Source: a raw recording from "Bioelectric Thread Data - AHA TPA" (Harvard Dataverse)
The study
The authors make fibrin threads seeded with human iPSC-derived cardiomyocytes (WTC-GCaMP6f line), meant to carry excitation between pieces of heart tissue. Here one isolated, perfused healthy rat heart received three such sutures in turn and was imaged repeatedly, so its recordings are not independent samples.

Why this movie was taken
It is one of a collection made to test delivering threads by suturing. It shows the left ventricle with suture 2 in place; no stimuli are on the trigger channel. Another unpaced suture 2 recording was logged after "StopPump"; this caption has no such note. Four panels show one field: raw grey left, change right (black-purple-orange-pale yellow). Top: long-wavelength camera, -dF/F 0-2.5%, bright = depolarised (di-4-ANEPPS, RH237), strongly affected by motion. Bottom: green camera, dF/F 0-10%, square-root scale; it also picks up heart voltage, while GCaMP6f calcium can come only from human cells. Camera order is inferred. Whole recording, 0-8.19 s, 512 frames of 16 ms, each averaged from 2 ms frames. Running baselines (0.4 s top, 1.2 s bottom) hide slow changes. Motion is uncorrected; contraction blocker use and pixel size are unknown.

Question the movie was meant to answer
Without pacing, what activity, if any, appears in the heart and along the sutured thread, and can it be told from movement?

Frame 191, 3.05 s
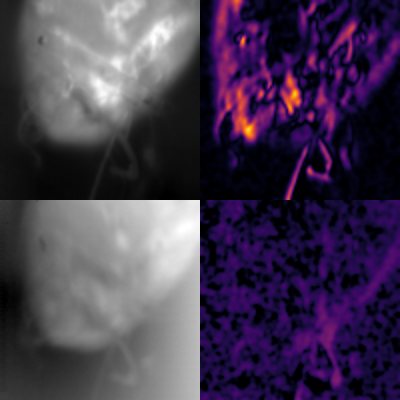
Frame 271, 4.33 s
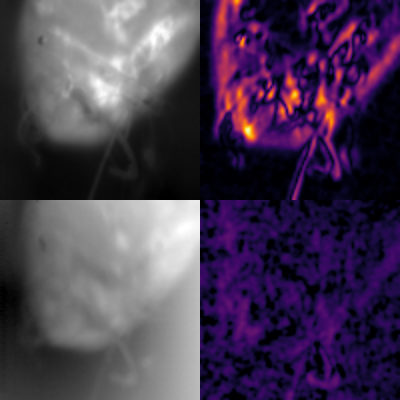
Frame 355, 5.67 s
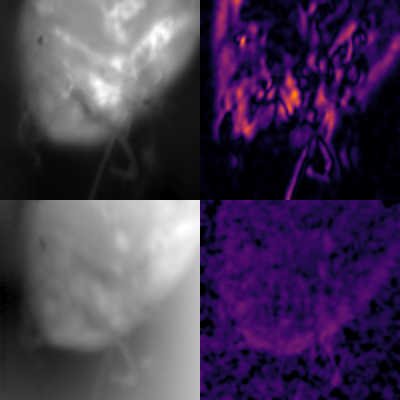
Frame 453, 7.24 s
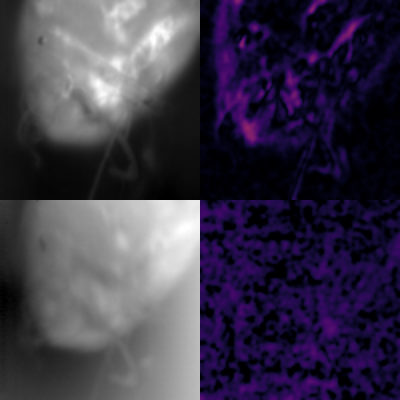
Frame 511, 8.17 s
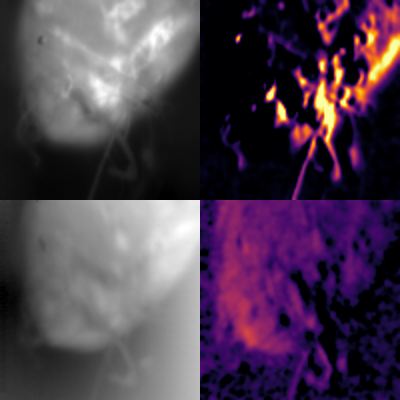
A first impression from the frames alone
A rim of dye-light loss around the apex appears about 0.10-0.16 s after excitation: a probable contraction signature hidden under the swing. Seen: a smooth crescent along the apex, often continuous with the first flank, brightens in the dye panel with little or no green. In the sheets it falls about 0.11-0.16 s after the beats at 3.81, 4.18, 4.55, 5.26, 7.07 and 7.79 s. It is weak or absent in frames at excitation or late in the cycle (0.93, 1.63, 3.03, 3.73, 4.20, 5.59, 7.00, 8.17 s). At 4.33 and 4.66 s both flanks and the apex lose light together while the straight strand shows paired edges. Those paired edges mean mid-swing, because the running baseline smears the strand to both sides. A sideways swing should make the flanks change oppositely, as at 0.06 and 0.22 s. Inference: the wall is drawing inward and the apex toward the base, so dark bath replaces tissue at the edge. Established: contraction follows the short rat action potential by tens of milliseconds or more, later when cool. This would extend the notes' single contraction-like displacement (after 7.07 s) to many beats, reinterpret the 'mixed' dye pattern at 4.33 s, and suggest contraction was not fully blocked. Main alternative: a mid-swing edge artefact of the 0.4 s baseline. Against it, mid-swing frames at other beat phases (3.73, 5.83 s) show no comparable dye crescent.

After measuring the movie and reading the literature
Tiny heartbeat twitch hidden beneath a larger sway
In one nearly motionless rat heart, the lower edge is nudged outward just after each electrical beat on average and then, about a tenth of a second later, drawn in by a few hundredths of a camera pixel, a movement mostly hidden by a larger sideways sway and probably, but not certainly, a weak contraction.

First, what failed or could not be done. No recording with a documented contraction blocker exists, and motion toward the camera cannot be measured, so the cause remains inferred. Apex-to-base shortening, central to the reader's account, did not repeat in 010: 11 of 21 beats, p = 0.37.

The question was whether a crescent of dye-light loss at the apex marks contraction beneath a sideways sway. The heart fires 23 times at 0.361 s intervals and sways irregularly with a period near 0.34 s. These rhythms are partly phase-locked but slip enough to be separated.

The rim is real and follows the beat. With sway and drift removed, it brightens at 96-160 ms in 21 of 22 beats (p = 0.002) and raw rim light falls in 18 of 22, so the running baseline did not make it. It also follows the sway: at one beat age its strength varies fourfold. The reader's strongest argument, both flanks dimming together, is a baseline effect: 94 of 95 such frames are mid-swing, regardless of beat timing.

The margins show a two-step movement. At 32 ms the apex goes outward by 0.09 display pixel; at 96-160 ms it is in by 0.06 in 18 of 22 beats, and the ventricle is narrower in 17 of 22. The second camera agrees for the apex (19 of 22, p = 0.002); for width in 009 it agrees in sign only (p = 0.09). A synthetic shrink is recovered and a pure light dip gives no movement. In 010 the apex moves in for 18 of 21 beats and width falls in 21 of 21, though the upper field also lifts in 17 of 21. 007, with little sway, shows inward movement in 9 of 10 beats, mostly at one margin and near two standard errors. 003, 004 and 005 were undecided. All are one heart.

I infer a weak residual contraction, about 0.7 likely, mixed with a rigid lift. The main rival is a beat-triggered rock or turn, which projection could show as narrowing. The late length minimum in 009 comes from the upper field descending, not the apex rising, a further reason not to claim apical drawing-up.

Scale matters: under 0.1% of the heart's dimensions, against 1-10 pixels in contracting hearts. This heart is nearly uncoupled mechanically; why is unknown. The nearest paper I opened, PMC7264405, already notes slight residual motion under blebbistatin. What is left is a time course for this heart, useful as a caution about edge signals. I did not test thread activity.

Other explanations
1. Beat-triggered rigid lift, recoil, tilt or out-of-plane turn, without narrowing from contraction of the viewed wall: 0.23 as the full account, likely a partial contributor. For: kick at about 32 ms in all 6 movies on average; upper field lifts in 010; length does not repeat. Against: both margins close in 21/21 beats of 010 and 17/22 of 009. A turn of a non-round heart could still narrow its outline.
2. Mid-swing or running-baseline artefact: 0.05 for the apical rim, about 0.9 for simultaneous flank dimming. For: 94 of 95 both-flank frames at mid-swing. Against, for the rim: swing removal and raw light.
3. Voltage or light change read as movement: 0.05 for 96-160 ms. For: whole-field green fits in 003, 004 and 005 show sharp jumps at the upstroke, so leakage does occur there and early; green width at 32 ms is larger than red (0.139 against 0.052). Against: at 96-160 ms both cameras agree in sign, opposite to what leakage predicts; gain test.
4. Pump pulsation: 0.02 for the beat-locked part. Rim persists after 'StopPump' and the swing is irregular (0.343 +/- 0.042 s). Origin of the swing unknown; it also persists in 010.
5. Chance beat-swing alignment: below 0.05. For: partial phase lock at onset (R = 0.52), so some swing could be wrongly assigned to beats. Against: jitter tests and alternate-beat agreement.

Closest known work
Nearest: PMC7264405 (opened at passages), beating versus blebbistatin-treated rabbit hearts; its Figure 1F caption mentions 'very little residual contractile motion' with blebbistatin. Same: small residual contraction and motion artefact in optical mapping. Differs: rabbit, drug known, no sway; the passages read give no beat-locked displacement kernel. Left as new: only this heart's sub-pixel time course.
PMC6224482 (opened at passages): marker-free tracking of contracting rabbit hearts, 1-10 pixel motion. Differs: no blocker, much larger motion. Its reported tracking precision, 0.1-0.4 pixel, is coarser than the effect here, which relies on regional fits and averaging over beats.
PMC10952556 (opened at passages): review of motion artefact in contracting hearts.
PMC13370694 (opened at passages): tracking plus ratiometry; warns about field edges and out-of-plane motion, which applies here.
PMC6004416 (not opened; abstract): cardiomyocytes on fibrin microthreads with strain tracking.

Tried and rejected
- Rim from swing alone, or beats alone: rejected (R2 0.55, 0.45, both 0.74).
- Simultaneous flank dimming as inward wall motion: rejected.
- Apex-base shortening as a repeatable sign: rejected, 11 of 21 beats in 010.
- Simple beat averages without swing removal: not used for 009 and 010; only these were possible for 003, 004 and 005, and they were undecided.
- First linear-swing fit: width, flank 1 and overall translation did not exceed the maximum of 200 whole-kernel nulls; width reached p = 0.03 with second-order terms.
- Green width at 32 ms: not used (inflated).
- Duplicate frames: none found.
- Processing: the 0.4 s baseline does create the flank effect, but not the rim's beat-locked part, seen in raw light. 8-bit, gamma-encoded, 16 ms averaged frames limit sub-pixel size and timing (+/-16 ms). Two-dimensional projection could turn rotation into apparent narrowing and is not excluded.

